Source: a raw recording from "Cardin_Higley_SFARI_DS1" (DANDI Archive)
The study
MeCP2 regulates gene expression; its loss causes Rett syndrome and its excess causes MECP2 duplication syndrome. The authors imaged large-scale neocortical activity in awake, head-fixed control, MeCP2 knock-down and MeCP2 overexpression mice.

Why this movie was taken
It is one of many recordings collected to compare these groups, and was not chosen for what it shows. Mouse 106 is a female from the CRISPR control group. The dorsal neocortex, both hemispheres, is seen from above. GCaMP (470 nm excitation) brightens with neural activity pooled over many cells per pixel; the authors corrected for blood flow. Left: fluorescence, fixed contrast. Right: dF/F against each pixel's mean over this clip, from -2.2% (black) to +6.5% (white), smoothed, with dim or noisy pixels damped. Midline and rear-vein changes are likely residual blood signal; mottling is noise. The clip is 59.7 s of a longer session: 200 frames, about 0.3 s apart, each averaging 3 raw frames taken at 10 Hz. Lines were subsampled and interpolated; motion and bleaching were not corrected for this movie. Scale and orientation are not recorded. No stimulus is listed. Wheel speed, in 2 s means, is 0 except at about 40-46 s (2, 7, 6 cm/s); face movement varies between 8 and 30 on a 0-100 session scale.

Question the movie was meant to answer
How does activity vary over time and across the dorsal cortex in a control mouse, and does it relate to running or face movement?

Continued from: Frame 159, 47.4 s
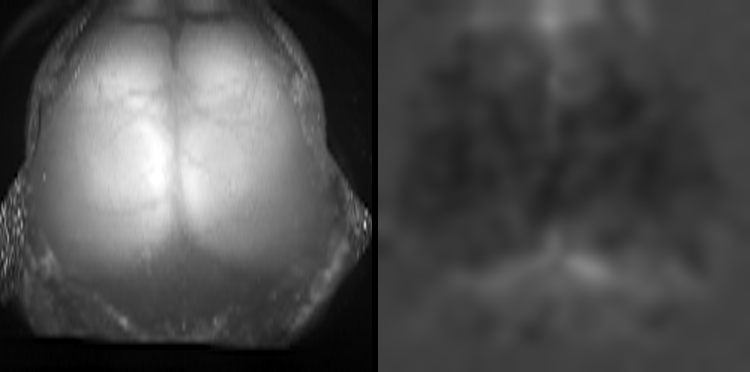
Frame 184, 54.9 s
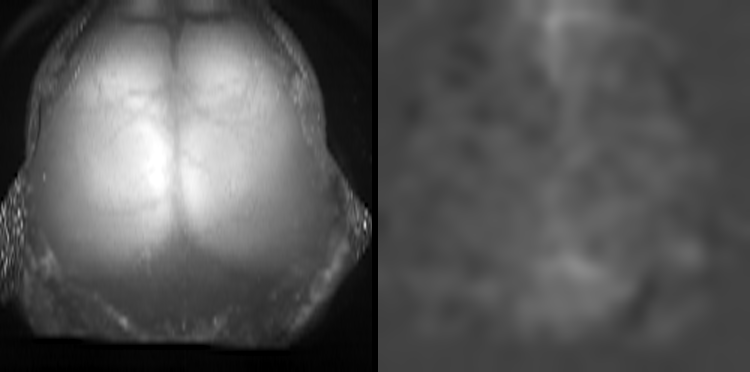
The cortex returns to small fluctuations around its mean after running, and frontal and posterior areas partly separate. The shared low deepens to about 1% below the mean at 47.7 s and is gone by 48.3 s, a brief dip like those before running. Medial areas rise about 1% at 49.5 s. From 50.1 to 51.6 s anterolateral and lateral frontal cortex stays near or up to 1% above its mean while somatosensory, retrosplenial and visual areas sit about 0.5-1% below theirs. Mean face movement has fallen to 12 at that point, so this relative frontal engagement is not tied to vigorous facial movement. The paired hindlimb or trunk areas do not clearly re-engage while the wheel is still, which further supports their link to stepping.

At 52.5-53.1 s both hemispheres are roughly 1-1.5% below their mean in somatosensory, retrosplenial and visual areas and less in frontal cortex. This low is not centred on the frontal midline, so reduced shared thalamocortical or arousal-linked drive is plausible; correction error remains possible. Cortex is near its mean by 53.7 s and about 0.5-1% above it at 54.9 s.

The rear veins drop to their mean at 47.7-48.0 s, rebound to nearly 4% at 49.5 s and vary before falling to about -1.5% around 53 s, so this is not a simple washout after running.

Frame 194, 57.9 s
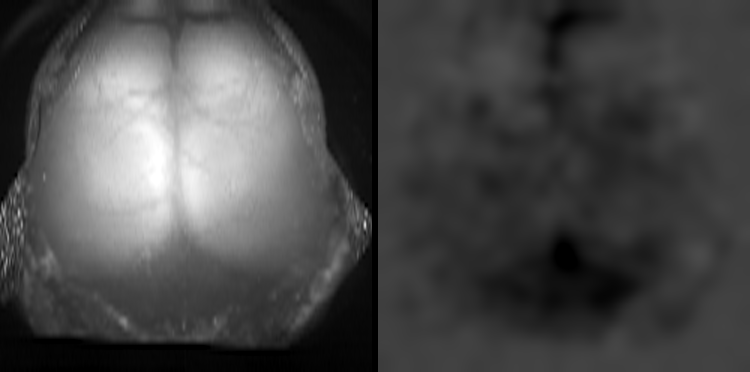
The cortex slips into two weak lows while the wheel is still, with only a brief return near its mean between them. From 54.9 s medial areas fall to roughly 0.5-1% below their mean by 55.5-55.8 s, recover by 56.4 s, then fall again from 57.0 s. By 57.9 s somatosensory, retrosplenial and visual areas are about 0.5-1% low on both sides, while much of lateral frontal cortex stays near its mean. Reduced shared thalamocortical or arousal-linked drive could do this, as at 52.5 s. Posterior areas rose more during running, which lifts their clip mean and may slightly exaggerate their deficit.

At 57.0 s anterolateral cortex is about 0.5-0.8% up on both sides, perhaps weak re-engagement of the motor or orofacial network, though close to noise.

The rear venous confluence swings far more, dropping to about -2% by 55.5 s, nearly recovering, then dropping again by 57.3 s. It accompanies both lows, so residual blood signal probably deepens them, particularly the first, which centres on the midline.

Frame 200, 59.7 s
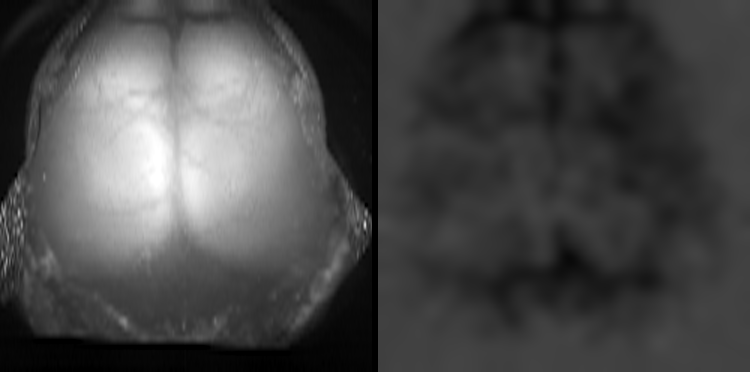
The cortex sinks from its weak posterior low into a broader one, then partly recovers as the clip ends. Somatosensory, retrosplenial and visual areas dip first. By 58.5 s frontal cortex joins them and most of both hemispheres lie about 1-1.5% below their mean. The low lasts until about 59.1 s, longer than a one-frame swing, so reduced shared thalamocortical or arousal-linked drive is plausible. But the midline and rear veins drop below -2%, so residual blood signal probably deepens it.

By 59.7 s medial posterior cortex is nearly back to its mean while frontal and lateral areas remain about 0.5-1% low, reversing the 57.9 s pattern. A running-raised posterior mean therefore cannot explain these regional differences alone.

Across the minute, this control cortex shows mostly shared bilateral fluctuations at rest. The one running bout brings its most sustained elevation and distinct medial activity, but a single bout cannot establish a consistent relationship. Outside running, mean cortical level tends to be higher when mean face movement is higher, but both also drift upward before running, and the rear veins follow face movement at least as closely, so a neural link is not secured.

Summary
Neurons in the dorsal cortex admit calcium when they fire, so GCaMP reports activity pooled over many cells. In other work, callosal and thalamic connections coordinate areas and arousal-linked neuromodulators shift them together (PMC10238096). Here, while the mouse stood still (0-40 s), both hemispheres mostly fluctuated together within 1-2% of their mean, with lows at 4.5, 7.5, 12.3 and 22.2 s and brief highs at 34.8-35.4 s and 39.6 s. A paired anterolateral network, probably motor or orofacial, rose at 14.7 s and more strongly, to about 2%, at 16.8 s. During running most of the cortex stayed raised, from 40.8 to about 45.6 s. Paired medial areas, probably hindlimb or trunk somatosensory and motor cortex, stood out from 41.1 s, peaked at 43.8 s and faded by 46.8 s. Cortex then returned to small fluctuations, with frontal areas above posterior ones at 50-52 s, ending slightly low. Many one-frame swings, notably at 42.9 and 44.4 s, are fast for GCaMP and largest over the veins; residual blood signal or correction error probably contributed. The surface vessels stayed in register, so sideways motion is unlikely; motion in depth is not excluded.

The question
The movie answers this partly. Activity varied mainly as shared bilateral changes, with smaller regional patterns. Running coincided with the most sustained elevation, averaging about 3% in paired medial and retrosplenial areas and about 1.3% in lateral and lateral frontal cortex; 22.2 and 59.7 s show low states without running. This suggests a link, but it rests on one bout, 2 s wheel means cannot order onset, and residual blood signal inflates some changes. At 39.9 s the first rise had already collapsed. Face movement relates loosely: in 2 s means without running, cortical level rose and fell with it (correlation about 0.7), low during 2-12 s and high at 34-36 s. The correlation weakens to about 0.4 before running once slow drift is removed, and to about 0.2 across the still periods once the vein signal is removed, and cortex dropped at 46-48 s while face movement stayed high. So a neural link to face movement is possible, not shown. One control mouse says nothing about MeCP2 effects.

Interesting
First, the paired medial areas stayed distinct during running (41.1-45.9 s), faded over about a second and did not clearly return at rest. This could be stepping-related feedback and motor drive. I am moderately confident that it is neural, since it exceeds its surroundings by up to 2.4% with no sideways shift of the vessels, and less so about the area. A similar pair was higher during running than rest in another control mouse of the dataset. Atlas registration, hindlimb stimulation maps and averaging over many bouts, aligned to paw video, would test it.

Second, anterolateral cortex rose on both sides at 14.7 and 16.8 s without running, and was relatively raised at 50-52 s. Mean face movement was low then (12-15), so it may reflect brief whisking or licking hidden by 2 s averaging, or internally generated motor activity. My confidence that it is neural is moderate, and low for any behaviour. Frame-aligned face video could test it.

Third, lateral frontal and lateral somatosensory cortex rose least during running, so running-linked drive may not recruit areas equally. My confidence is low, since expression, tissue curvature and residual blood signal differ by area, although the undamped fluorescence shows the same ranking. Comparing many bouts with calcium-independent 405 nm or GFP controls, and recording spikes there, would help.

